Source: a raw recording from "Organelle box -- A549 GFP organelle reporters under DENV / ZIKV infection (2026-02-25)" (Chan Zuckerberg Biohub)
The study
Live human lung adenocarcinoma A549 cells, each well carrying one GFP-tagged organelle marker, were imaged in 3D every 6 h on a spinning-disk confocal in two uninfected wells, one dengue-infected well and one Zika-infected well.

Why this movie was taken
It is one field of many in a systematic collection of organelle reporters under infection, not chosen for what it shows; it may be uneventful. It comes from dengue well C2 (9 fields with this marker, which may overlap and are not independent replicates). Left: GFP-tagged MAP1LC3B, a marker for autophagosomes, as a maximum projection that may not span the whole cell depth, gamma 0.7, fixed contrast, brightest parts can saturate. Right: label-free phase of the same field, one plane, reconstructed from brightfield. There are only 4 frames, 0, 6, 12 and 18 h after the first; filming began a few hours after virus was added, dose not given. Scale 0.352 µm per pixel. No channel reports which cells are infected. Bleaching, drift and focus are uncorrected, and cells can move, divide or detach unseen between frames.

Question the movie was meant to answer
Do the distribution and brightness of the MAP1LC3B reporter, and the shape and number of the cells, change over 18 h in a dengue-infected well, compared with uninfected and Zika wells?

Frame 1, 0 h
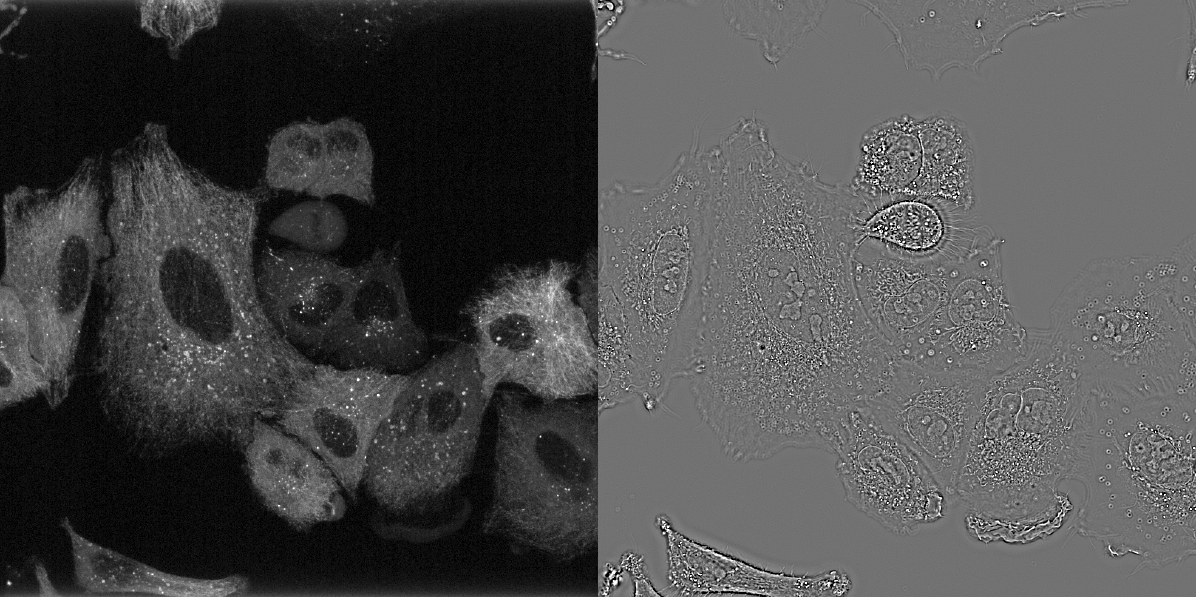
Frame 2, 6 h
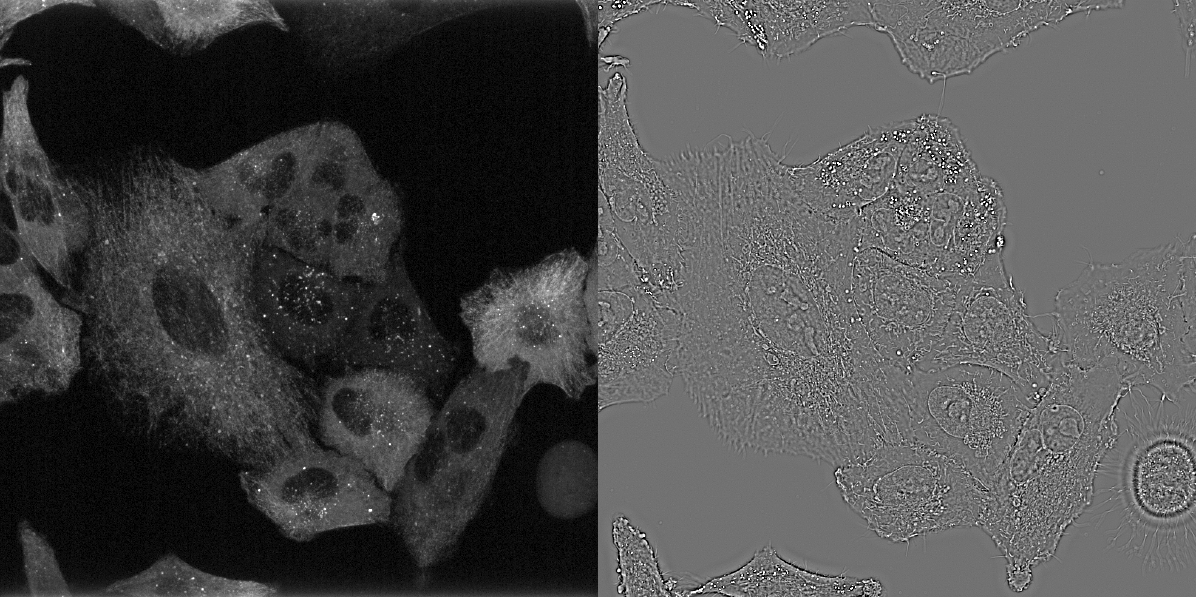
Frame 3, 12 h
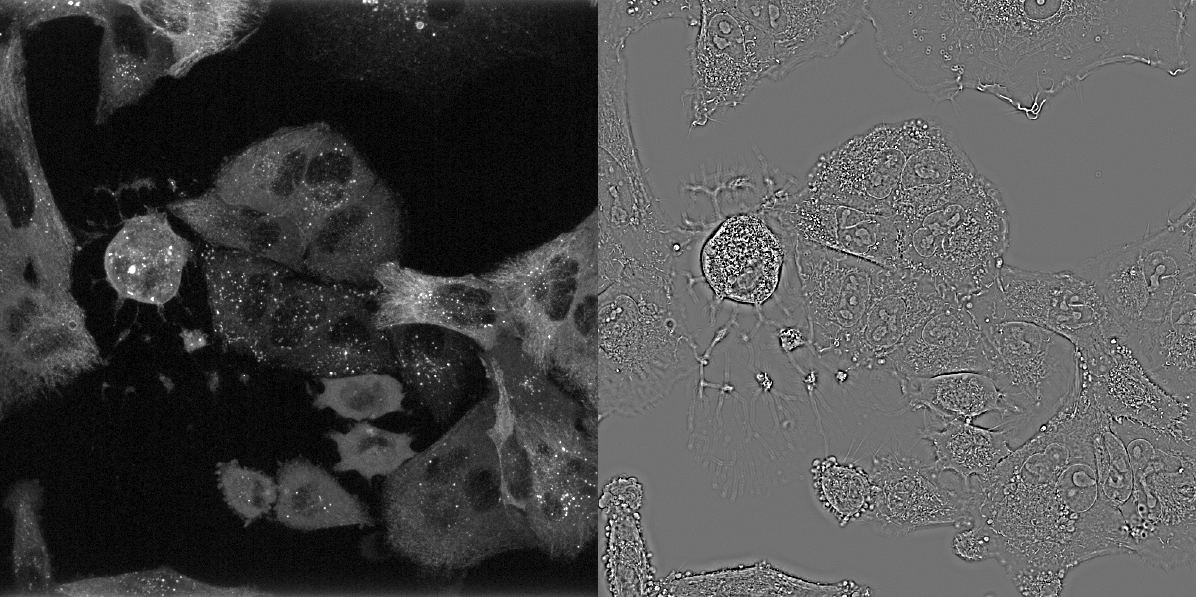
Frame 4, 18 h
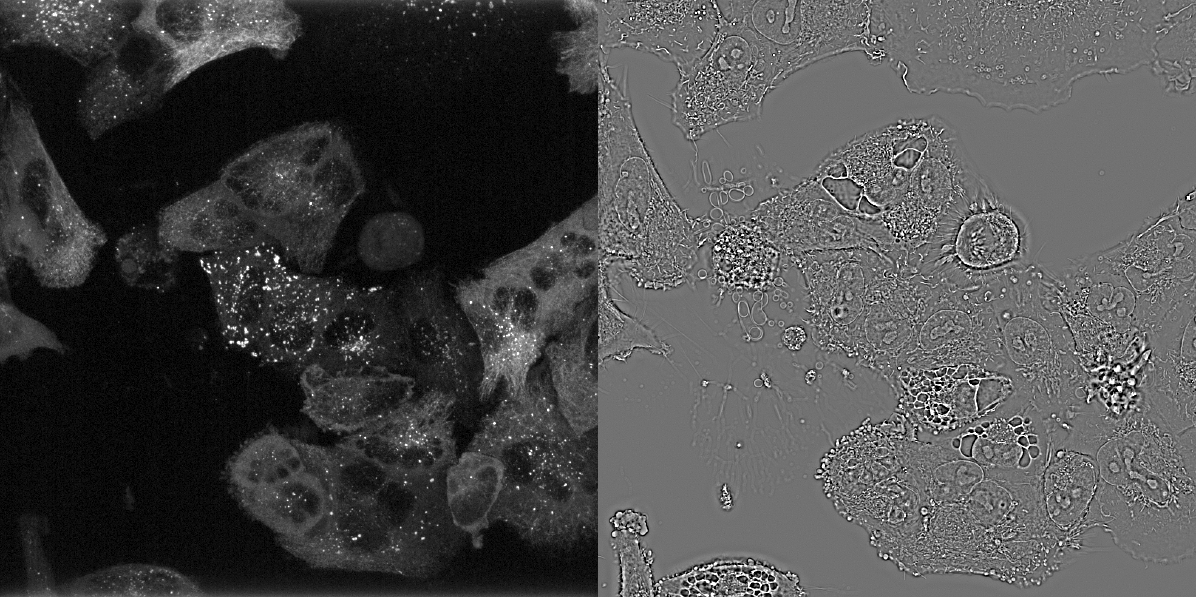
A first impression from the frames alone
LC3B puncta amass at the border facing the dying cell, raising the possibility of debris uptake. The brightest puncta cluster in the cytoplasm nearest the giant cell's remnant and shed lumps, and many lie at the margin facing them. At 12 h a row of puncta already lined that margin, and a bright shed lump lay just outside it; by 18 h that lump had largely faded or gone. The notes explain the build-up only by autophagosome turnover. The cell may instead be taking up fragments, with LC3 conjugated to phagosomes (LC3-associated phagocytosis is known elsewhere), or the puncta may contain GFP from the dead cell. Against this, the upper neighbour touching the remnant stays poor in puncta, and a puncta-rich cell at the upper edge has no visible dying neighbour.

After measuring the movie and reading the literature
LC3 spots brighten; debris uptake not shown
In one dengue-exposed field, a dim cell beside a dying cell filled with bright LC3 spots that leaned toward the dying cell at 12 h but were spread through the cell by 18 h, while all four followed pieces of debris were still outside it, so debris uptake is not shown.

Tests that debris uptake needs and that cannot be run here come first: labelled cargo inside the puncta, transfer of GFP between differently labelled cells, flux or single-membrane LC3 reporters, and the unprojected stack. The one direct test available, whether identifiable debris disappears into the cell, came out against it: 4 of 4 lumps followed from 12 to 18 h remain outside, including the one said to have gone. They lose GFP but keep their phase outline. Leakage or quenching in dead material would explain this (inference).

The build-up itself is seen. In one dim cell territory, puncta rise from 3% to 19% of the area over 18 h while the cytosol stays level, making it the most puncta-rich patch by a contrast-normalised score in the six movies examined.

The spatial claim is half right. At 12 h the brighter puncta lean toward the dying cell, and this survives all 12 variants of outline and threshold; by number the lean holds in 4 of 12. The other free margin is nearly as dense, so edge positioning could produce it. At 18 h, when the puncta are brightest, no variant shows the lean (0 of 12). Some bright clusters remain near that margin, but the brightest is 25 µm away. A maximum projection, with saturation at 18 h, could distort positions at the margin; it is unlikely to make the rise.

Nearby death is a poor predictor. Two other neighbours of this corpse are poor in puncta. Around seven other phase-dense or rounded bodies, chosen by eye, puncta are enriched at two, similar at three and lower at two. The two enriched cases, and the late timing of the main rise, count in favour of a link and are not explained away.

Across fields, puncta area ends higher than it began in 3 of 3 dengue fields and 1 of 1 Zika field and lower in 2 of 2 uninfected fields, at five settings. A plain top-hat measure did not agree for DENV_5, and two dengue fields dip at 6 h. With one infected well per virus and no infection reporter, cause is untested.

Best account: cell-autonomous accumulation of autophagic structures, plausibly infection-linked, beside a dying cell by chance (about 75%). The nearest paper opened already reports raised LC3 puncta in dengue-infected A549 cells (PMC8540618). LC3 on phagosomes holding dead cells (PMC3901117) and engulfment by airway epithelium (PMC7448217) make the proposal plausible in general. What is left is one cell's transient lean at 12 h, compatible with uptake of tiny vesicles (about 7%) but not evidence of it.

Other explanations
1. Uptake of debris with LC3 on phagosomes (LAP-like), about 8%. For: adjacency, robust 12 h bias of bright puncta, steepest rise after collapse. Against: 4 of 4 lumps still outside, no bias at 18 h, two other neighbours poor, no punctum resolvable around phase-dense cargo. A dense body about 4 µm wide by a nucleus has a spot beside it but no closed GFP ring. Sub-resolution vesicles remain possible.
2. Dead-cell GFP carried over, about 3%. The four lumps lost about 135 units and punctate signal gained about 439; the corpse lost about 1,190, so it could suffice in amount. Rough budget from a saturated projection.
3. Edge positioning of organelles as main account, about 11%; may also explain the 12 h pattern alongside the best explanation. For: the other free margin is similar, and the margin by a live neighbour lower (4.2%). Facing and other free edges were not tested against each other statistically.
4. Projection, saturation or display artefact as whole cause, about 3%. A maximum projection can stack puncta from different depths, favour bright ones and misplace them relative to the margin; 115 px saturate at 18 h. It could shape the margin pattern, but is unlikely to make a sixfold rise over flat cytosol.

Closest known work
NEAREST: PMC8540618 (opened, passages): DENV2 in A549 raises LC3-II, autophagic vesicles and LC3 puncta (immunofluorescence at MOI 10, 36 h). Same cell line, virus family member and marker; differs in fixed staining and no relation to dying neighbours in the passages read. Left as new: only one cell's transient 12 h lean toward a dying neighbour, which is not a finding by itself.
PMC3901117 (opened, passages): review of LC3 recruitment to phagosomes holding apoptotic, necrotic or entotic cells. The proposed mechanism; here no cargo or internalisation is shown.
PMC7448217 (opened, passages): airway epithelial cells engulf apoptotic cells; no LC3 puncta result in the passages read.
PMC8229618, PMC5605700 (abstracts only): LAP of apoptotic material in blood-separated tissues and Sertoli cells.
PMC3848819, PMC10611120 (abstracts only): dengue induces autophagy; GFP-LC3 knock-in HeLa screen.

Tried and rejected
A plain top-hat survey ranked filament-rich bright cells in uninfected wells highest, so a contrast-normalised score replaced it. The 'empty' GFP control in a check overlapped retraction fibres at 12 h and was not used. Puncta rings around phase cargo: none resolvable; no positive control for that test was available. A check returned no output and was rerun as a check. My first draft miscounted the surveyed bodies as six; there are seven. DENV_2, ZIKV_3, uninfected2_3 and uninfected1_6 were not opened (limit of five).

